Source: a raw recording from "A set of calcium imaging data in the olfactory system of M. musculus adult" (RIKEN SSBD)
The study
In vivo two-photon GCaMP imaging of sensory neuron cell bodies, their axon terminals in glomeruli, and mitral/tufted cells, comparing activity during different kinds of nasal airflow and during odors at several dilutions.

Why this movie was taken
It is one trial of many, not chosen for its content. It films the olfactory bulb of a living mouse, thought to show mitral/tufted cell dendrites in glomeruli (inferred). GCaMP (variant not recorded) brightens when calcium rises. Odor: octylamine 1:100, with periodic airflow, one artificial sniff per 0.6 s (both inferred from labels, the airflow also from signals). A related recording used continuous airflow. Both panels show the same 509 x 24 µm strip, 0.66 µm per pixel. Top: fluorescence in gray, lightly smoothed. Bottom: dF/F against the mean of 47-52 s, blurred by 4 µm: black no change, red +30%, yellow +80%, white +150% or more, blue -25%, cyan -50%. There are 207 frames, 0.106 s apart, each the mean of 3 scans, covering 47.0-68.8 s of a 76 s recording. Odor onset, about 54 s, is only inferred from signals in sampled trials of the series; its end is unknown. There is no breathing trace and no correction for motion, bleaching or detector offset.

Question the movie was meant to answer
Does fluorescence along the strip change around the odor period under periodic airflow, and if so where, when and in which direction?

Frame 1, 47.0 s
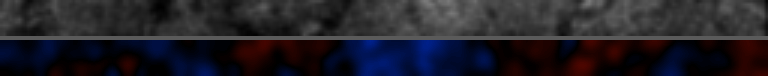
The strip crosses the glomerular layer of a living mouse's olfactory bulb, where mitral and tufted cells probably spread their apical dendritic tufts. In mice, sensory axons carrying one receptor type converge on a glomerulus and release glutamate onto these tufts, while periglomerular and short-axon cells inhibit or gate the exchange. Many sensory neurons also respond to airflow pressure, so each sniff can drive the bulb without odor. GCaMP reports the resulting dendritic calcium, which lags and smooths the spikes and synaptic input. The experiment asks how octylamine changes this activity when air arrives as one artificial sniff about every 0.6 s: some glomeruli may be excited, others suppressed.

The tissue is now in its pre-odor state, about 7 s before the inferred onset, and its activity is uneven rather than silent. A stretch of neuropil near the middle, about 100 µm long and so roughly glomerulus-sized, has calcium signal modestly below its own baseline mean, although its raw fluorescence is among the brightest here. Small patches on either side sit slightly above theirs. The dip could be a trough between airflow-driven calcium rises, but one frame cannot separate that from slow spontaneous fluctuation, tissue motion or noise.

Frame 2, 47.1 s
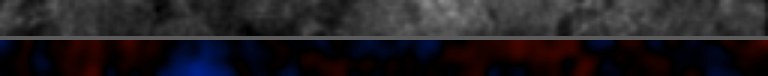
The mid-strip dendritic neuropil is back near its baseline one frame later, so its dip was not a sustained low-calcium state, and the slow spontaneous fluctuation offered earlier now looks unlikely. A recovery within about 0.1 s could still fit the start of an airflow-driven rise, because glutamate from sensory axons can depolarise the tufts within tens of milliseconds and GCaMP can begin brightening on this timescale. Noise is a poor explanation: the step is about 7%, whereas the same neuropil varies by only about 2% from frame to frame in companion recordings under continuous airflow.

A different, narrower patch, roughly 45 µm wide and well to one side of the first, now averages about 6% below its baseline. It moved only about 3% in this interval, which is within its ordinary frame-to-frame variation, so no calcium event needs to be inferred there. Sniff-locked activity in the mid-strip would have to recur about every 0.6 s, which these two frames cannot show, and slight brain movement cannot be excluded from them alone.

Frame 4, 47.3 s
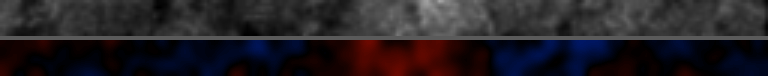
The mid-strip neuropil has gone from about 7% below its baseline, through it, to an average of 8% above in about 0.3 s, so its dendrites are probably taking up calcium together. The rise spans about 120 µm at 47.2 s, and its strongest part narrows to about 70 µm by 47.3 s. It covers about the same glomerulus-sized territory that dipped earlier, while the dark gaps in the tissue stay nearly in place. Motion therefore fits this region less well. A likely cause is airflow-driven glutamate release from sensory axons onto tufts sharing one glomerulus, since no odor is expected yet. A repeat about 0.6 s later would support this.

The narrow side patch has drifted back toward baseline, as expected of noise. Neuropil beside the active region has just slipped below its mean; lateral inhibition is possible, but a one-frame dip is no evidence for it.

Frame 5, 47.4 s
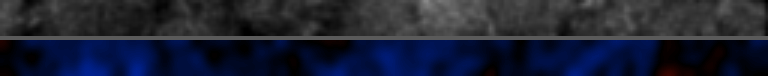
Nearly the whole strip of glomerular neuropil drops below its baseline together, mostly by 2-9%, and the mid-strip tufts go from about 8% above their mean to 7% below it in about 0.1 s. The drop is largest in the mid-strip and in two territories either side of it, and nearly absent toward one end, so it is not a uniform loss of light. One reading is that several glomeruli have reached the trough between two artificial sniffs at nearly the same time, when sensory axons release least glutamate. Companion recordings favour this: the strip's average signal cycles every 0.6 s in a repeat of this trial with periodic airflow, but not under continuous airflow.

The speed is still awkward, because calcium extrusion and GCaMP unbinding often take a few hundred milliseconds, and inhibition can stop calcium entry but cannot empty the indicator. A small focal shift could sharpen the fall, although fine structures keep their positions to within about 0.7 µm. The airflow-driven explanation for the mid-strip rise remains the leading one.

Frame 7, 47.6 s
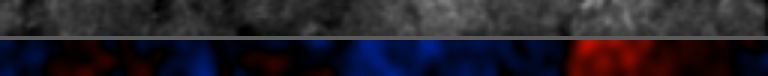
Dendrites in one territory to the side of mid-strip are probably taking up calcium together, while the mid-strip tufts stay low. From about 7% below baseline at 47.4 s, the signal there climbs over two successive frames to an average of 13% above its mean, across about 55 µm, with a weaker rise continuing for another 50 µm. The active zone stops abruptly at a dark gap that stays in place, as expected if tufts confined to one glomerulus share the same sensory input.

The mid-strip tufts fell further, to an average of 14% below their mean at 47.5 s, and have now partly recovered. Their previous trough was about 0.5 s earlier, so a sniff-locked cycle gains support, though one repeat is weak evidence. Elsewhere mitral and tufted cells of different glomeruli peak at different sniff phases, which could explain these opposite changes. Uniform dimming cannot explain them; uneven motion remains possible.

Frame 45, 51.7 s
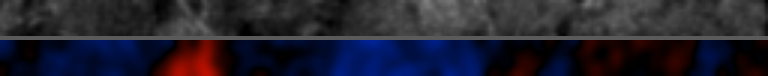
The tissue is still in its pre-odor state, with dendritic calcium in selected glomeruli rising and falling once per artificial sniff. The mid-strip tufts were lowest at 51.1 s, about 12% below baseline, climbed to roughly 15-20% above it at 51.4 s across about 105 µm, and are low again at 51.7 s. Their cycle has repeated every 0.60 s since 47 s. A broad territory nearer one end follows the same period at about half the size, peaking roughly 0.1 s earlier. Airflow-driven glutamate therefore probably reaches different glomeruli with different delays. The mid-strip rhythm is absent in companion recordings under continuous airflow, which ties it to the air pulses.

A narrower territory, about 40 µm wide, is high at 51.0 and 51.7 s, when the mid-strip is low, but it has kept no regular rhythm since 47 s, so this may be irregular input rather than a fixed opposite phase. The territory that brightened at 47.6 s is near baseline now, so its response varies between sniffs.

Focal motion is now a weaker rival. Thin processes in the narrow territory brighten with it, as calcium-loaded dendrites would, and structures do not shift with the air cycle.

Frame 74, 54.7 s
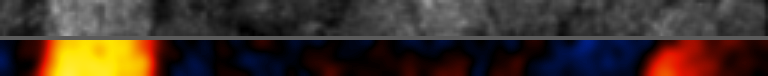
Octylamine has probably reached the nose and begun driving selected glomeruli. Dendrites across a territory about 70 µm wide, slightly below baseline at 54.6 s, rise to roughly 70-80% above it one frame later. The step far exceeds the airflow-linked changes before it, which mostly stayed below 20%. It fills the neuropil between two dark gaps that stay in place, which motion would not readily explain. Many tufts in one glomerulus were probably excited together by sensory axons carrying an octylamine-sensitive receptor, releasing glutamate nearly synchronously as a sniff delivered odor.

A second territory toward the opposite end reaches about 40-50% across a smaller core. Part of it and the tissue beside it were mildly raised 0.6 s earlier, so airflow may contribute there.

Selectivity is clear at this instant: the mid-strip tufts have only returned to baseline in their usual small cycle, and the narrow territory stays near or slightly below baseline. Because the narrow territory was irregular before odor, its lack of a rise here says nothing yet about inhibition.

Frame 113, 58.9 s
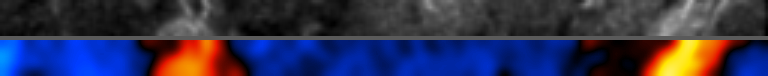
Octylamine has set each glomerulus on its own course. Within about 0.3 s of onset, mid-strip tufts joined the response, reaching about 125% above baseline at 55.1 s. They then faded over about 1.5 s to small sniff-linked ripples around baseline, 0.6 s apart. Dendrites toward the opposite end rose almost at once to 150% or more and have declined since 56 s, now swinging between about 50% and 125% with the sniffs. Falling sensory drive, from receptor adaptation or inhibition of the axon terminals, could shrink both responses while leaving them coupled to sniffing.

The first territory peaked at about 95%, fell below baseline by 55.3 s, and now stays about 10-20% below. Across the dark gap, the narrow territory started as it fell, at about 55.0 s, and pulses once per sniff between roughly 10% and 60%, with its thin dendrites standing out. Inhibition between them could explain the handover. So could sensory axons of the first glomerulus being driven so strongly that they stop firing.

The 60 µm of neuropil between the narrow territory and mid-strip sank to about 18% below baseline, and tissue at one end to about 30%. In other recordings, mitral and tufted suppression usually accompanies reduced glutamate release (PMC8059884), so lost input is as plausible as lateral inhibition.

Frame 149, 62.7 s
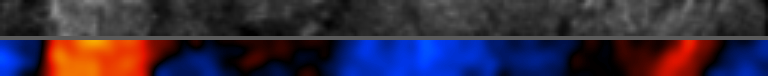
The odor has probably ended, and the glomeruli switch state together. At about 60.7 s, 6 s after onset, the narrow territory gives its last sniff-linked pulse of about 60% and falls to baseline within 0.3 s. Mid-strip tufts lose their ripple and settle about 25% below baseline. Over the same half second the opposite-end territory drops from about 90% to 50%. Companion trials, including two under continuous airflow, switch at the same time, as expected of a stimulus ending; the valve time itself is not recorded.

New activity then begins. The neuropil between the narrow territory and mid-strip, about 17% below baseline during odor, starts sniff-linked pulses of 20-25% from 61.2 s. The first territory, suppressed since shortly after onset, climbs steadily from about 61.8 s to 45-50% by 62.6 s, filling the same 70 µm between dark gaps. Its earlier excitation had therefore been cut short, not lastingly adapted. Release from inhibition could produce both rebounds, and off responses are known in nearby juxtaglomerular neurons (PMC3578271). Alternatively, axons silenced by strong odor may resume firing as it clears.

Mid-strip suppression is probably a real loss of drive rather than a focal change, since structures barely shift and neighbouring tissue brightens at that moment.

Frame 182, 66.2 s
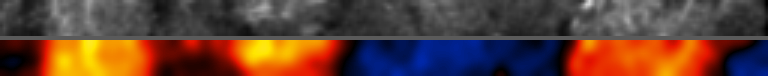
Activity after the probable end of odor builds in a different set of glomeruli from the one active during it. The first territory rose to about 80% by 64.3 s and now holds 40-65% above baseline with little sniff modulation, probably because input or calcium outlasts each sniff. The territory between the narrow one and mid-strip, suppressed during odor, pulses each sniff from about 15% to 65-70%, and up to 85% in its brightest part. It is a different glomerulus from the narrow one, which stays within about 15% of baseline. Next to the opposite-end band, a territory quiet for most of the odor now pulses from about 5% to 40-50%. The band itself, left over from its strong odor response, swings between about 15% and 45%.

Delayed excitation or rebound in glomeruli suppressed by octylamine would fit. So would slowly clearing odor reaching sensitive receptors, or airflow driving these glomeruli harder than before.

Mid-strip tufts are recovering: they cycle again, from about 15% below baseline to near it, out of step with the new pulses. Each pulse fades over about 0.3 s, plausible for a fast GCaMP. The repeat trial keeps this rhythm while continuous-airflow trials lose it after odor, so airflow probably paces it.

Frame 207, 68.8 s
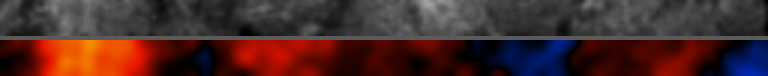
The late activity persists to the end of the movie, about 8 s after odor probably ended, in the same set of glomeruli. The first territory is least affected by sniff phase, staying roughly 40-60% above baseline and only slightly weaker than at 66.2 s, so its tufts probably receive sustained drive or clear calcium slowly. The territory between the narrow one and mid-strip climbs from about 25% to 85-90% at 68.5 s, then returns near 20%. The two territories toward the opposite end swing together between about 5% and 50%, so their low values now mark a trough, not the response ending. One oblique, dendrite-like band there stays slightly higher, but is weaker than one sniff earlier. The narrow territory, so active during odor, stays below about 20%.

Mid-strip tufts run about half a cycle apart from these pulses, falling to about 13% below baseline at the others' peak, then rising 6% above it, so their suppression has largely lifted. They kept the same timing within the air cycle as before odor. The opposition is therefore more likely a stable difference in sniff phase between glomeruli than a new inhibition, though lateral inhibition could contribute. The falls take 0.2-0.3 s and tissue structures barely shift, so focal movement is probably a minor part of the rhythm.

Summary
Mitral and tufted dendrites (cell type inferred) probably receive glutamate from sensory axons within each glomerulus, while local interneurons limit that input. Before odor, mid-strip tufts cycled by about ±11% every 0.60 s and the first territory by about ±6%, 0.1 s earlier. The mid-strip rhythm is missing in companion trials under continuous airflow, so the air pulses probably drive it. From 54.7 s, octylamine probably excited the first territory (to about 95%, ended within 0.5 s), the opposite-end territory (150% or more, then declining) and the mid-strip (about 125%, fading to ripples). A narrow territory beside the first pulsed with each sniff from 55.0 to 60.6 s. Neighbouring tissue fell 10-30%.

At about 60.7 s all of this switched, probably because odor ended. The narrow territory stopped and mid-strip tufts sank about 25%. The neuropil between them, suppressed during odor, began sniff-linked pulses at 61.2 s that grew to about 85%. The first territory rose again from 61.8 s to about 80% and stayed high. Tissue beside the opposite-end band also began pulsing. Mid-strip tufts recovered by the end.

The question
Yes, calcium signal changes around the odor period, selectively and in both directions. Increases begin at 54.7-55.1 s in four territories: the first, opposite-end, mid-strip and narrow ones. A second set of increases begins at 61.2-61.8 s. Decreases during odor are clear in the first territory (10-20% below baseline), in the neuropil between the narrow territory and mid-strip (about 18%) and at one edge (about 30%); the mid-strip decrease follows odor. Later recovery argues against bleaching, and structures stay in place to within about 1 µm, though focus is uncorrected. A second trial with the same settings repeats the sequence closely. Attribution to octylamine and to its ending remains inferred, because no valve times are recorded.

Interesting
1. The first territory fired briefly at onset, was suppressed through odor, then was excited for seconds afterwards. With continuous airflow it instead pulsed throughout odor in two companion trials, so airflow pattern changes its response. Strong drive may silence its sensory axons, or inhibition and rebound may act; the sequence is firm, the cause a guess. Image axon terminals and tufts together across dilutions, then block GABA receptors locally.

2. Different glomeruli carry the during-odor and after-odor activity: the narrow territory stops as its neighbour starts. Off responses occur in juxtaglomerular neurons (PMC3578271), but slow odor clearance could also recruit sensitive receptors. The switch is firm. Vary odor duration with an odor sensor: a true off response should follow the end of odor.

3. Mid-strip tufts and the after-odor territory peak about 0.3 s apart in the air cycle, and the mid-strip kept its timing from before odor. This could let sniff phase label glomeruli. In other recordings suppression mostly reflects reduced glutamate (PMC8059884), so lateral inhibition is not required. Image glutamate and calcium together with odor-free air at several pulse rates, adding a calcium-insensitive reference.

